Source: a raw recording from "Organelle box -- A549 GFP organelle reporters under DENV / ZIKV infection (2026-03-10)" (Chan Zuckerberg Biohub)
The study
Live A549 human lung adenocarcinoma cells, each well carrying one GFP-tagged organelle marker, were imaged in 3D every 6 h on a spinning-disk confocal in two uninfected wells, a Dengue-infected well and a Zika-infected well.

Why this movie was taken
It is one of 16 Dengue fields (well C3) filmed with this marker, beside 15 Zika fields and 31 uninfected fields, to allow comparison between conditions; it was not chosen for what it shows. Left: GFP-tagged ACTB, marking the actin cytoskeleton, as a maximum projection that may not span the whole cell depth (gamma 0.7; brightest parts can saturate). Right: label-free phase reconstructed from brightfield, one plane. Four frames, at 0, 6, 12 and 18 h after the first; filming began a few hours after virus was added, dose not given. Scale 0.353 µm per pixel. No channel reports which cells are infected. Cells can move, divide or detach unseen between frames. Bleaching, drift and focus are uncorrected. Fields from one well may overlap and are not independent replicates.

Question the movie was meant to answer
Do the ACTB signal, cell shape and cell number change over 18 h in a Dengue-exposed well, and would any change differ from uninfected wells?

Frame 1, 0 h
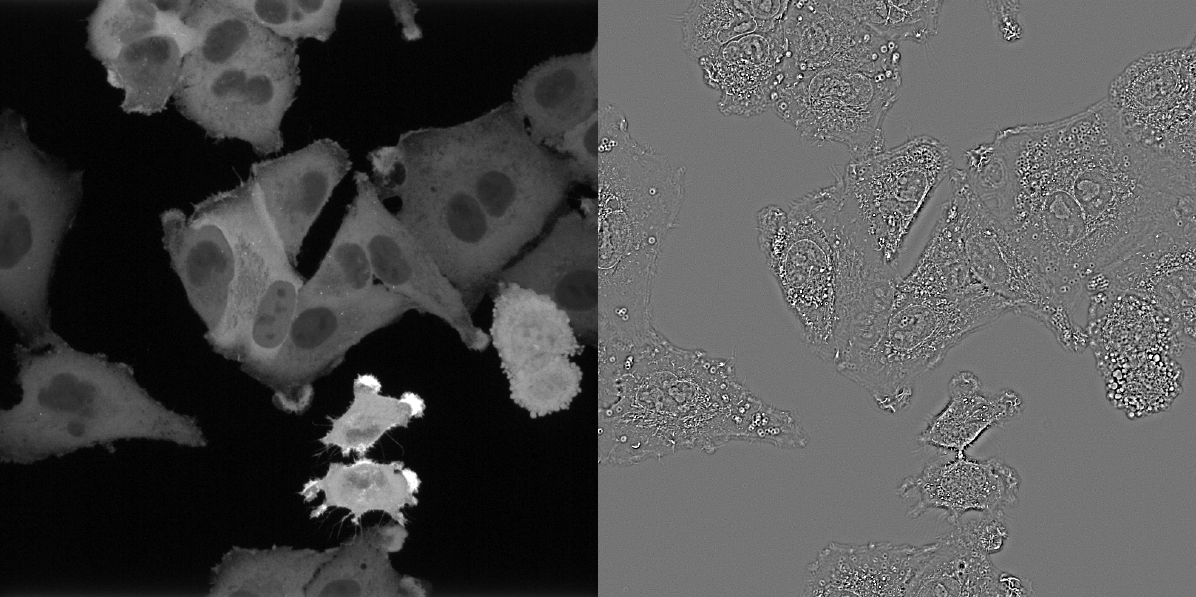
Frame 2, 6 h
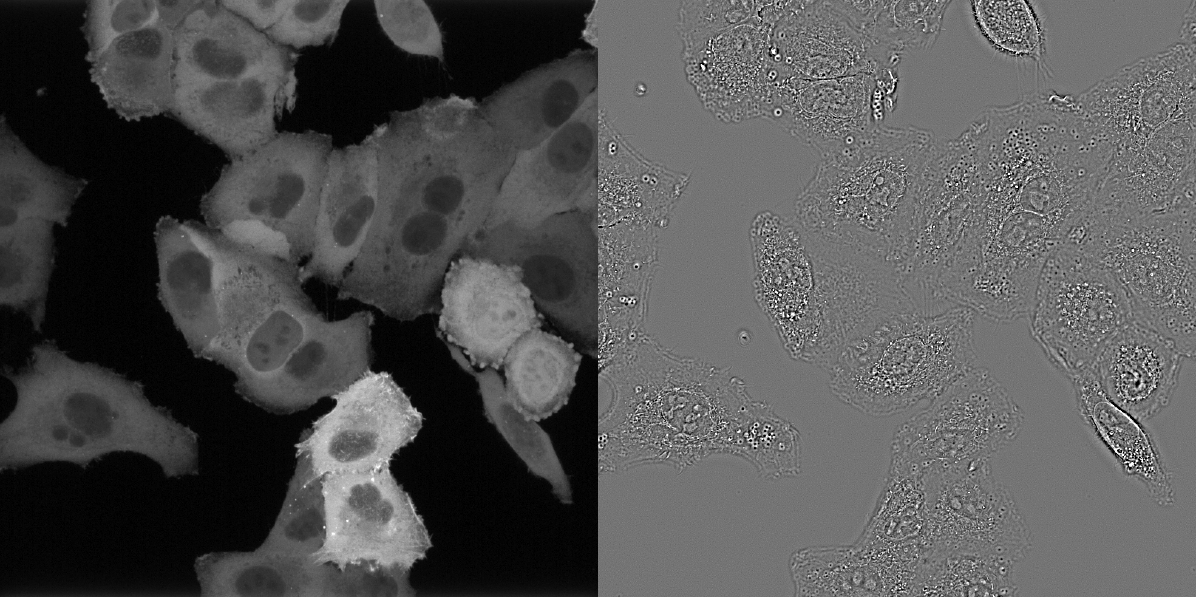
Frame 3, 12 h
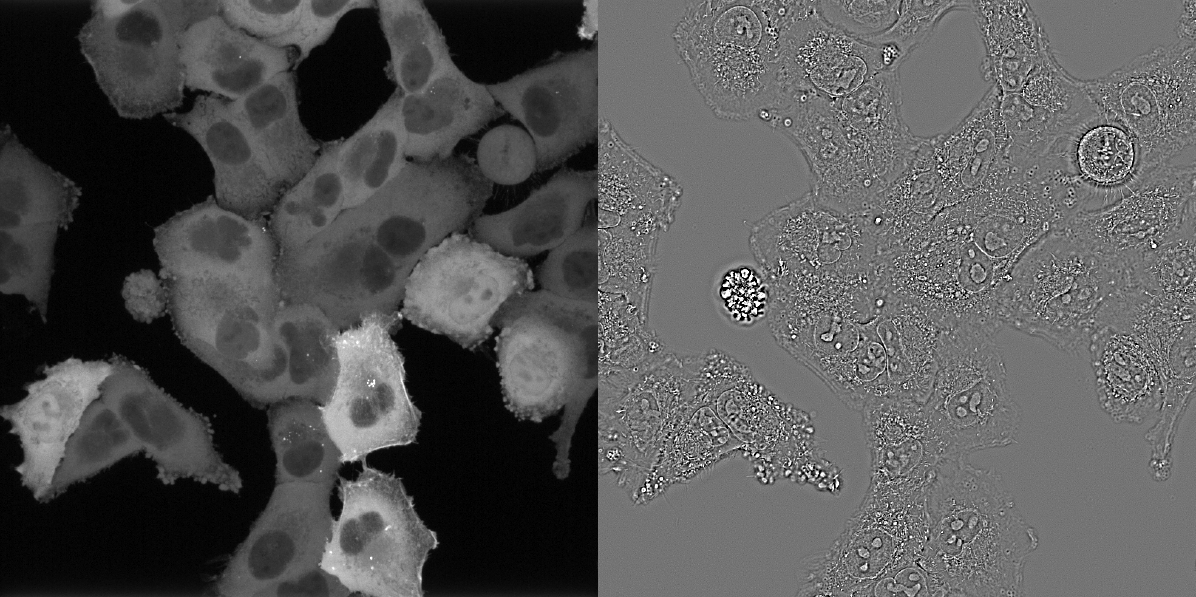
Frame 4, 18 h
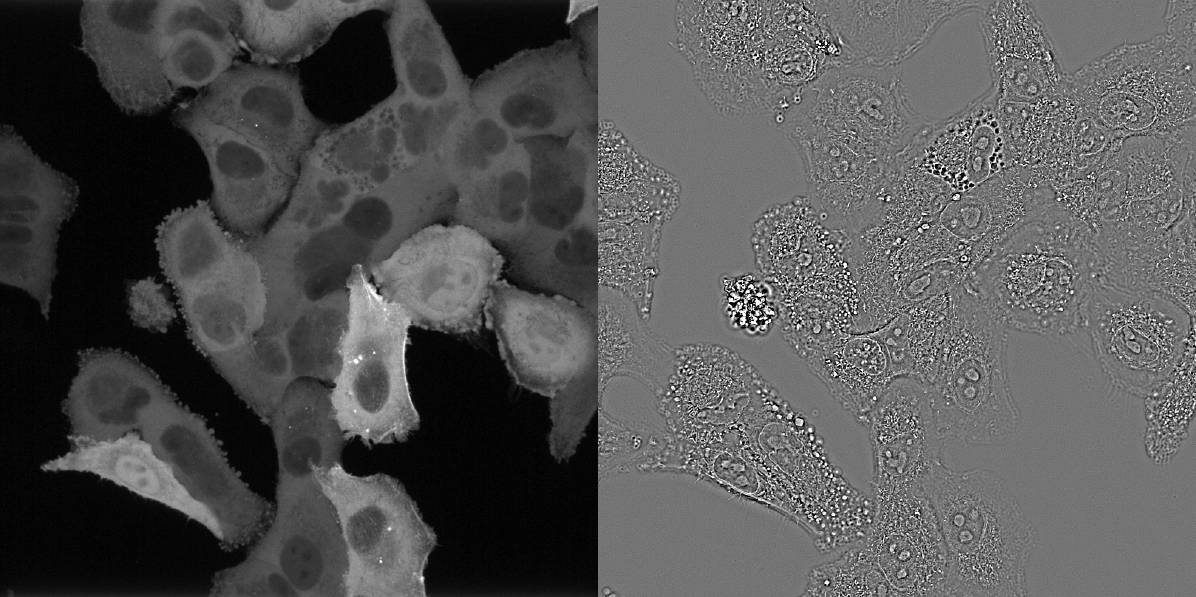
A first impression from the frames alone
A patch-bearing cell fills with ACTB-excluding, phase-dark vacuoles within 6 h. At 18 h this cell is packed with round bodies that exclude ACTB and look dark in phase, while its neighbours are not. It already had a juxtanuclear patch at 12 h, so organelle crowding may precede swelling. The cell remains flat and attached, which does not look like the shrunken presumed apoptotic body. ER-derived vacuolation is known for Zika; swollen endosomes, macropinosomes or lipid droplets could look alike. This is one cell, and the onset falls between frames.

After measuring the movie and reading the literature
Two Dengue-well cells gain fluid-like vacuoles within hours
Between 12 and 18 hours of filming, two flat, attached lung cells in one Dengue-exposed well (in two of three fields opened) filled with small round bodies that exclude actin signal and look watery, while no such packed cell was seen in two uninfected fields; whether the virus caused it is untested.

What cannot be tested comes first: nothing marks infected cells, no compartment is labelled, and five other movies are too few for a rate. Cause and mechanism are therefore inference.

What is seen is sound. In one flat cell, phase-dark round bodies go from 0 at 12 h to 26 at 18 h, at looser and stricter thresholds too (3 to 41, 0 to 20), while the rest of the field stays level (59 to 58). They are about 2 um across with bright rims. The nucleus and paired nucleoli match between frames, so this is very probably one cell changing. As a group the bodies exclude ACTB: mean index 0.059 against -0.003 +/- 0.016, with none of 556 shifted copies as high. Individually only 16 of 26 are dark, and two simpler tests failed.

It repeats once. A second cell, in DENV_8 of the same well, goes from 0 to 15 bodies in the same interval, with the same group-level ACTB exclusion. Two of three Dengue fields, none of two uninfected and no clear case in one Zika field: two cells from one well. Isolated vacuoles occur in uninfected cells. Detector counts alone do not separate conditions, since dying cells and edges score as high.

The raw-data handling is an unlikely source. A maximum projection fills holes rather than making them, which may explain the partial ACTB contrast; the phase is a single plane, so it can miss bodies elsewhere and could make a cell look vacuolated only at that height. Nuclei are sharp in both frames. The 6 h interval hides the onset and order.

Dark phase beside bright nucleoli favours fluid over lipid. ER and swollen endolysosomes or macropinosomes remain open. The patch idea is weak: this cell had an ACTB-dim juxtanuclear patch at 12 h, but the vacuoles surround it (2 of 26 within 7 um of its centre), other patch-bearing cells did not vacuolate, and automatic patch measures did not establish a link.

The nearest opened paper, a review (PMC6971992), describes ER-derived vacuolation in Zika infection; Dengue vacuolates blood monocytes (PMC8121593), and perinuclear ER clusters form in Zika and Dengue infection (PMC10754076). What is left as new is small: a live, label-free view of two Dengue-exposed A549 cells. Commitment: real fluid vacuolation 0.88, virus-caused 0.5. Decisive tests: blind counts over all 62 fields, then ER, LAMP1, dextran and BODIPY with viral antigen.

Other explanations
1) Swollen endolysosomes or macropinosomes (0.45, any cause): round, discrete, around a juxtanuclear zone; not excluded by anything here. Needs LAMP1 and dextran. 2) Sporadic or culture stress, unrelated to virus (about 0.4): only 2 cells in one well; isolated vacuoles in uninfected cells. Against: 0 packed cells in 2 uninfected fields, a small sample. 3) Lipid droplets (0.08): exclude actin, but expected bright in this phase. 4) Dying, blebbing cell (0.03 for the target): presumed dying cells are rounded with bright lobes; this one is flat. 5) Focus, display or projection artefact (0.03): both channels changed, within one cell outline, rest of field unchanged. 6) Cell swapped between frames (0.07): nuclear and nucleolar match argues against.

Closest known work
Nearest opened: PMC6971992 (passages), a review of Zika and ER that summarises time-lapse and EM of ER-derived vacuoles and paraptosis-like death (Monel 2017; primary not available). Same: live infected cells vacuolating. Differs: Zika, ER origin reported there. PMC9555206 (opened, passages): 217 of 247 virion-positive Zika-infected neural progenitors had vacuoles; EM. Differs: Zika, neural. PMC8121593 (opened, passages): Dengue co-culture vacuolates blood mononuclear cells, 82.5% against 24.1% mock at 24 h, linked to TNF-alpha. Same: Dengue; differs: fixed, stained leukocytes. PMC10754076 (opened, passages): Zika, and Dengue similarly, concentrate ER in perinuclear compartments; 50-300 um2 and rising from 16 h are Zika figures. A possible, untested account of the patch. PMC9267113 (abstract only): drug-induced macropinosome vacuolation in A549. Left as new: only a label-free live view of two Dengue-exposed A549 cells, if infected.

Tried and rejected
Measurements against the reading. Smoothed-minimum detectors under-ranked or missed the target. LoG hits and a stricter bright-rim version also fire on cell edges, blebbing cells and ordinary texture: strict maximum per 81-px window was 21 in the target, but 28 in ZIKV_8 (12 h), up to 16 in DENV_14 and up to 16 in DENV_8 (at a dead body), 7 at most in the uninfected fields. DENV_14 scores 11-14 from 0 h on. Whole-field counts are therefore not vacuole counts, and identification of packed cells relies on looking at the hits. Yes/no and centre/annulus ACTB tests were not discriminating; 10 of 26 target bodies are not ACTB-dark at their centre. Automatic patch fraction at 18 h: Dengue 0.129, 0.109, 0.105; Zika 0.108; uninfected 0.061, 0.099, overlapping in practice and mixed with nuclei, so no patch-infection link; a patchier look of Dengue islands is unblinded. Not run for lack of movies: blind per-cell counts over all fields and patch-versus-no-patch rates.

